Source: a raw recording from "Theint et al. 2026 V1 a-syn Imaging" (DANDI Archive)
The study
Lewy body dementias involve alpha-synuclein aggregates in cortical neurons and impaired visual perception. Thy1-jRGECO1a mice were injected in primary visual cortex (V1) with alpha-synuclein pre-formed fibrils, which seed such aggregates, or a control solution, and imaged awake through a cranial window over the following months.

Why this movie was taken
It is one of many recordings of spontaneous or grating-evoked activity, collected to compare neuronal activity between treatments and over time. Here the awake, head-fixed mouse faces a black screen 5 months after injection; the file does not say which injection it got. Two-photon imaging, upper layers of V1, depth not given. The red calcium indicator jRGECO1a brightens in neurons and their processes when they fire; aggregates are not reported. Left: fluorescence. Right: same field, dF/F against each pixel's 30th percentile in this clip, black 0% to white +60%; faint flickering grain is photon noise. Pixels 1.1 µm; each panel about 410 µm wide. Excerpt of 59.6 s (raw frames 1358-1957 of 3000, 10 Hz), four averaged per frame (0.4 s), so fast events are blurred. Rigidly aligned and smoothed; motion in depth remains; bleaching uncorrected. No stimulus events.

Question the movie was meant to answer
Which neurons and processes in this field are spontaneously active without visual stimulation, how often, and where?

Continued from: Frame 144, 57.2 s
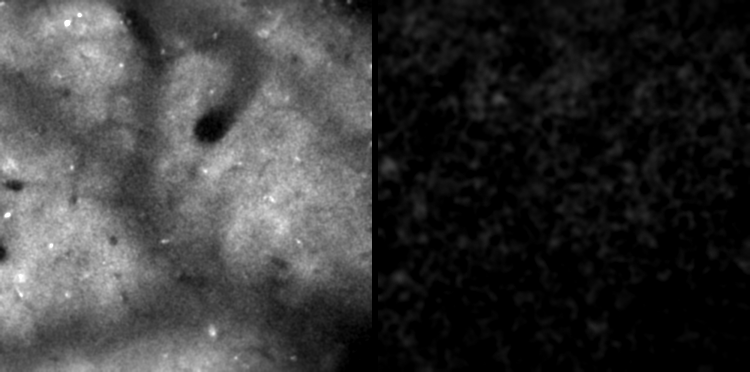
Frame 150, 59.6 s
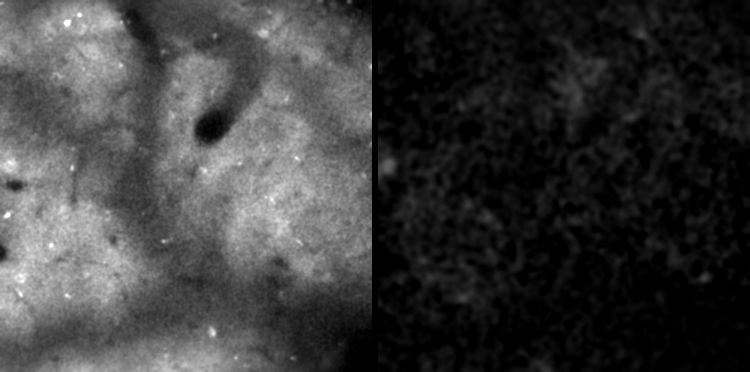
The neuron beside the small capillary fires again soon after clearing its burst, and probably once more as the clip ends. Its calcium is faint at 57.2 s, clearly raised at 57.6 s, lower at 58.0 s and weak by 58.4 s. The neuropil lifts only slightly at 57.6 s, so a few spikes are likely. From 59.2 to 59.6 s the soma climbs again, to nearly 20% above its surroundings, well beyond its earlier fluctuations, while the field is steady; its peak lies beyond the excerpt.

At 58.4 s almost the whole field drops to about 4% below baseline, then rebounds within 0.4 s. Fine structure does not shift with it, so a change in brightness or shading, or a momentary lull in input, is at least as likely as movement. The rebound is strongest beyond the vessel, by about 7%, and includes several small spots that mostly fade by 59.2 s. I would not call it a volley.

Over the excerpt, the vessel-side neuron, the ring-shaped neuron and this one give the clearest repeated activity; most other cells show no convincing firing, though weak responses could be hidden.

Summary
In awake V1, spikes admit calcium that jRGECO1a reports; pumps and exchangers then clear it while the indicator unbinds. Against a black screen, this patch stayed mostly quiet, with a few neurons firing in bouts. The vessel-side neuron was loaded at 0.0 s, burst again at 6.4, 8.0, 10.4–12.0 and 14.4 s, was modestly active at 16.4–17.6 s and burst twice more at 24.8 and 26.4 s, then stayed silent. A ring-shaped probable soma, also seen as an arch in fluorescence, was active at 16.4–18.0 s and probably again at 39.2–41.2 and 52.8–54.8 s; its rises near 20–24 and 36–38 s coincide with depth shifts. A neuron beside a small capillary burst from 54.4 to 56.4 s, rose again at 57.6 s and was rising at 59.6 s. Neuropil brightened broadly around 20.4, 22.8–23.2, 36.0 and, more weakly, 43.6–44.4 and 53.6–56.8 s, which may reflect shared input to dendrites and axons. The field also fell 4–7% below baseline at 24.4–25.6, 33.2, 38.4, 41.2, 42.8 and 58.4 s; reduced input, shading or movement could each contribute.

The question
Partly. Three cells show repeated activity: the vessel-side cell, with about seven bursts, all before 27 s; the ring-shaped cell, with about three probable episodes; and the capillary-side cell, with two rises and the start of a third after 54 s. Bodies at 47.2, 51.6 and 55.6 s are only possible. The vessel-side cell's process follows its soma; the long straight ones appear with depth shifts. The 20.4 s neuropil rise is the best candidate for a shared volley, because bright puncta did not brighten with it; those at 22.8 and 36.0 s coincide with depth displacement. Dips in the vessel-side cell are probably true silences, since neighbouring puncta held steady. True rates remain uncertain: averaging blurs spikes and one minute is short. Treatment effects cannot be judged.

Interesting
1. Neuropil rises without strong local somatic bursts, most cleanly at 20.4 s. In other V1 recordings, stimulus-independent neuropil modulations are highly coherent across the cortical surface (PMC5519560). Long-range axons or subthreshold dendritic input may dominate, perhaps with arousal. Moderate confidence that calcium contributes, low on source. Test with axon-only and soma-targeted indicators, plus pupil and running records.

2. Most tissue repeatedly falls below baseline, sparing one side at 38.4 s, without a clear change in fine structure. Other recordings in this dataset show field-wide dips of similar size. Quieter input, vascular shading or illumination changes may be involved; a fresh depth shift is less likely. Low confidence in any one cause. Test with a calcium-independent second fluorophore, a labelled plasma channel and volumetric imaging.

3. Two kinds of compact bright body must be separated. Several far-apart bodies brighten together with depth shifts and are probably steady structures, perhaps lysosomal indicator, lipofuscin or unhealthy neurites. The ring-shaped one also rises alone when focus is steady, so it is probably a firing neuron. Moderate to high confidence in the split, low on the identity of the steady bodies. Test with spectral imaging, then lysosomal and phospho-synuclein staining of the same tissue.

